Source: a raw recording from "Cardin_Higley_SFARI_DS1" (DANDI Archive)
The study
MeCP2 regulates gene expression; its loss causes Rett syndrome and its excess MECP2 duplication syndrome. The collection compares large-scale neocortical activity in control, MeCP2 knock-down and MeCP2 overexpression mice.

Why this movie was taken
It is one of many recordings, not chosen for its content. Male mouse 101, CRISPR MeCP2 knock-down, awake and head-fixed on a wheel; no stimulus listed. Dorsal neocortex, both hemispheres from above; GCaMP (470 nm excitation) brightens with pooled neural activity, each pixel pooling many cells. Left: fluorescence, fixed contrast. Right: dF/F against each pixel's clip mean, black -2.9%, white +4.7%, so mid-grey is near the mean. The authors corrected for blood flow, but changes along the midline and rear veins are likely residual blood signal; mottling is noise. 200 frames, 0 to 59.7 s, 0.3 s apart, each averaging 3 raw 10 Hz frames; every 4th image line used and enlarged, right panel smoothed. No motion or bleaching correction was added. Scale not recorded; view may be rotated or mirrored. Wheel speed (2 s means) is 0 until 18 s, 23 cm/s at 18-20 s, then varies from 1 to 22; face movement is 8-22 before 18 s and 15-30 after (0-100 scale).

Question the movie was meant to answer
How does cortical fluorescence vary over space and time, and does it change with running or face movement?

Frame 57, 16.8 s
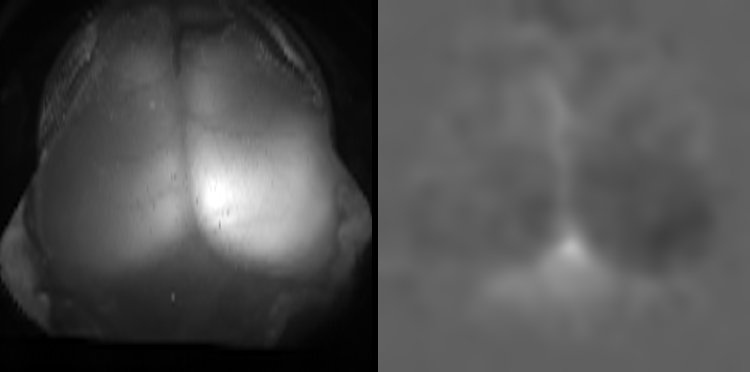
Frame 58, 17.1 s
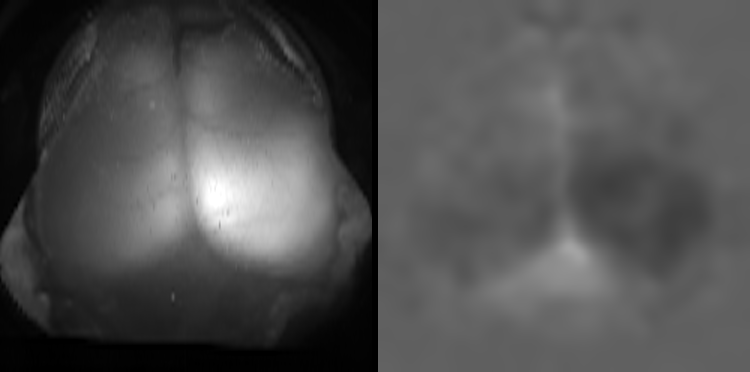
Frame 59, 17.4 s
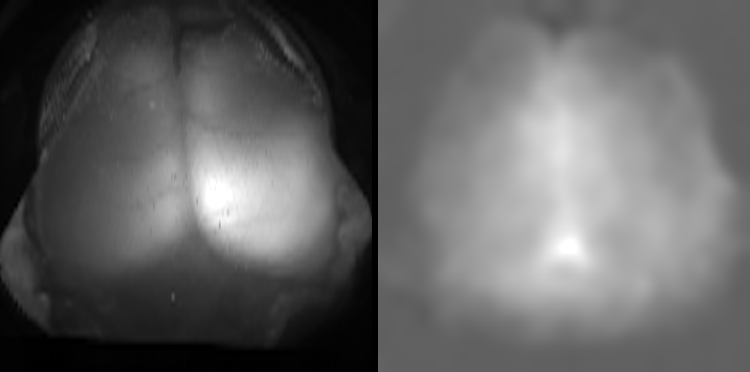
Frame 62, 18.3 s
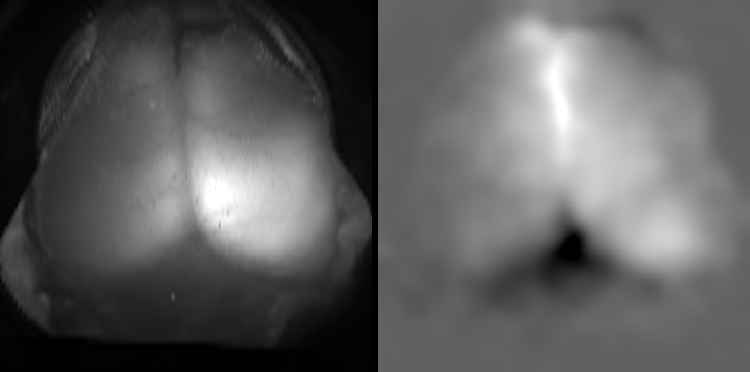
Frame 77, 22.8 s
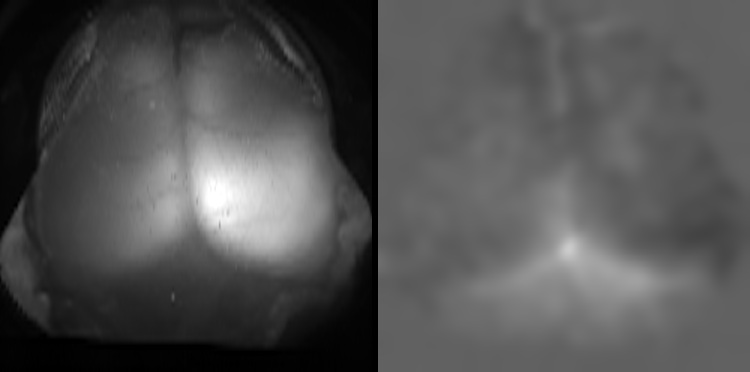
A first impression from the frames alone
Venous junction flips from bright to black within 0.3 s at running onset while the front midline stays bright. Seen: the junction is saturated bright at 17.4 s, black at 18.3 s, partly recovered at 18.6 s, black again at 20.4 s and bright at 22.8 s; the front midline stays saturated or bright until about 22.5 s. Established: GCaMP decay and capillary blood-volume changes are usually slower than a swing of over 7% in 0.3 s. Inference: running onset may redistribute venous blood or pressure between the two ends of the sinus, for example through abdominal contraction or posture, or may move the brain in depth. The opposed signs argue against one uniform blood or lamp change.

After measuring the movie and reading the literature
Rear vein junction darkens while front midline brightens
In one of ten run starts examined, the vein junction at the back of a mouse's brain turned from bright to dark within 0.3 s, returned once and then stayed dark for about 2 s while the front midline stayed bright, probably because blood shifted unevenly along the same drain.

Large veins on top of the mouse brain run back along the midline and join behind the cortex. In this movie that junction flips as the mouse starts to run. Midline and cortex brighten together at 17.4-18.0 s. From 18.0 to 18.3 s the junction drops from 6.8% above to 5.6% below its mean, returns to 7.8% above at 18.9 s, then stays low from 19.5 to 21.9 s while the front midline is 4.8-7.3% above. The first reader was right about this, but missed the full return.

The main limit is repetition. Measured against the pre-run level, junction and front are opposed in 11 of 17 frames here and in none at nine other run onsets in four movies, four of them from the same mouse. At eight of those nine the junction clearly brightened along with the front. Mouse 11 and the control mouse 107 show only shorter opposed spells at other times. So this is one event.

The fast steps are commoner. Four of five other movies have darkening steps over 5% in 0.3 s, and 19 of those 21 steps are mainly at the junction, some with the wheel still; the same mouse's other recording has none. Neither running nor MeCP2 loss is required.

What is seen is a change of light focused on a vein, well above noise, with no matching sideways motion. A tilted brain should also change beside the midline. The sustained change is -8.5% on the midline at the junction and about zero 35 pixels to either side, which speaks against tilt. The fast step is broader, however, and depth motion was not measured. Small cortical shifts do correlate with junction brightness in two other movies.

That it is blood is inferred. No second colour channel, raw 10 Hz frames, pressure or muscle record is in the files, so cause and mechanism are untested. The left panel carries the flip, but the record does not say whether it precedes the blood-flow correction. Averaging three 10 Hz frames could alias heartbeat into single steps, though hardly into a 2 s dark phase.

The nearest paper opened, PMC11931294, reports early emptying of draining and meningeal veins at locomotion, followed by a rise above baseline in draining veins only. Emptying then filling, and compartments that differ, are therefore known. What is left is the rear junction, opposite levels along one drain, and the speed of the switch. My search was limited, and Gao and Drew 2016 could not be read. Every run onset in the raw session, with reflectance, would settle it.

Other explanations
1. Depth motion or tilt of the brain under the skull (about 15%). For: rapid, movement-linked; the fast step reaches 60-90 px from the midline. In other movies cortical shift correlates with junction brightness at up to -0.68 (control 107) and -0.49 (mouse 101, other recording), though shifts are about 0.03 px and frame-to-frame correlations are weak, -0.13 to 0.18. Against: a tilt should give a front-rear gradient beside the midline too; the sustained one is almost confined to it. Depth was not measured.
2. Created by the authors' blood-flow correction (about 8%). Against: the left panel carries it; whether that panel precedes correction is not stated.
3. Averaging or excerpting (about 3%). Three 10 Hz frames are averaged and the heartbeat lies near or above the sampling rate (established knowledge), so aliased pulsation could add to single-frame steps; a 2 s dark phase is hard to get this way. Not testable without raw frames.
4. Lamp, camera, duplicates or clipping (under 2%): both signs at once, no duplicates, present in the unclipped panel.
5. Neural activity under the junction (about 2%): the change is focused on the vein; the general brightening from 17.4 s may be neural.

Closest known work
PMC11931294 (opened in passages), the nearest. 2343 locomotion events in 40 mice: fast early fall of total haemoglobin in large draining veins of the sagittal sinus and in meningeal veins; draining veins then rise above baseline, meningeal veins do not. It also cites sharp vein constrictions seen by Zhang et al. Same: fast large-vein change at running, in the direction of the first brightening here, and vein compartments that differ later. Left as new: the rear junction, opposite levels at two ends of one midline drain, and a switch within 0.3 s; 1 event.
PMC4181491 (opened): 29 dural vessels constricted, 8 did not respond, 3 dilated during locomotion. Same: mixed signs. Differs: single vessels, no sinus.
PMC12119086 (opened in passages): vessel changes raise apparent GFP fluorescence at locomotion onset; the sagittal sinus is suspected of contributing. Differs: no confluence.
PMC6893036 (opened, opening passages only): breathing modulates oxygenation during locomotion.
PMC4764666: not in the open collection, not read. Garborg et al. 2025 'Gut-brain hydraulics': seen only as a reference, not read.

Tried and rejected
Phase correlation returned zero for every frame and under-read an injected shift; replaced by a gradient fit that recovered injected shifts. Right-panel amplitudes rejected because of clipping. 'The junction goes dark at run onset' rejected: 0 of 9 other onsets. 'Step maps centre on the junction in all six movies', in my first version, withdrawn: the largest dark step in the same mouse's other recording is mostly midline, and several brightening steps are brain-wide. 'Needs running' rejected: 10 junction-centred steps fall in bins with wheel speed 0, in 2 of 5 other movies. A knock-down effect cannot be judged with one control mouse; that mouse has the most steps, 23. Searches on abdominal coupling and pressure found nothing relevant.

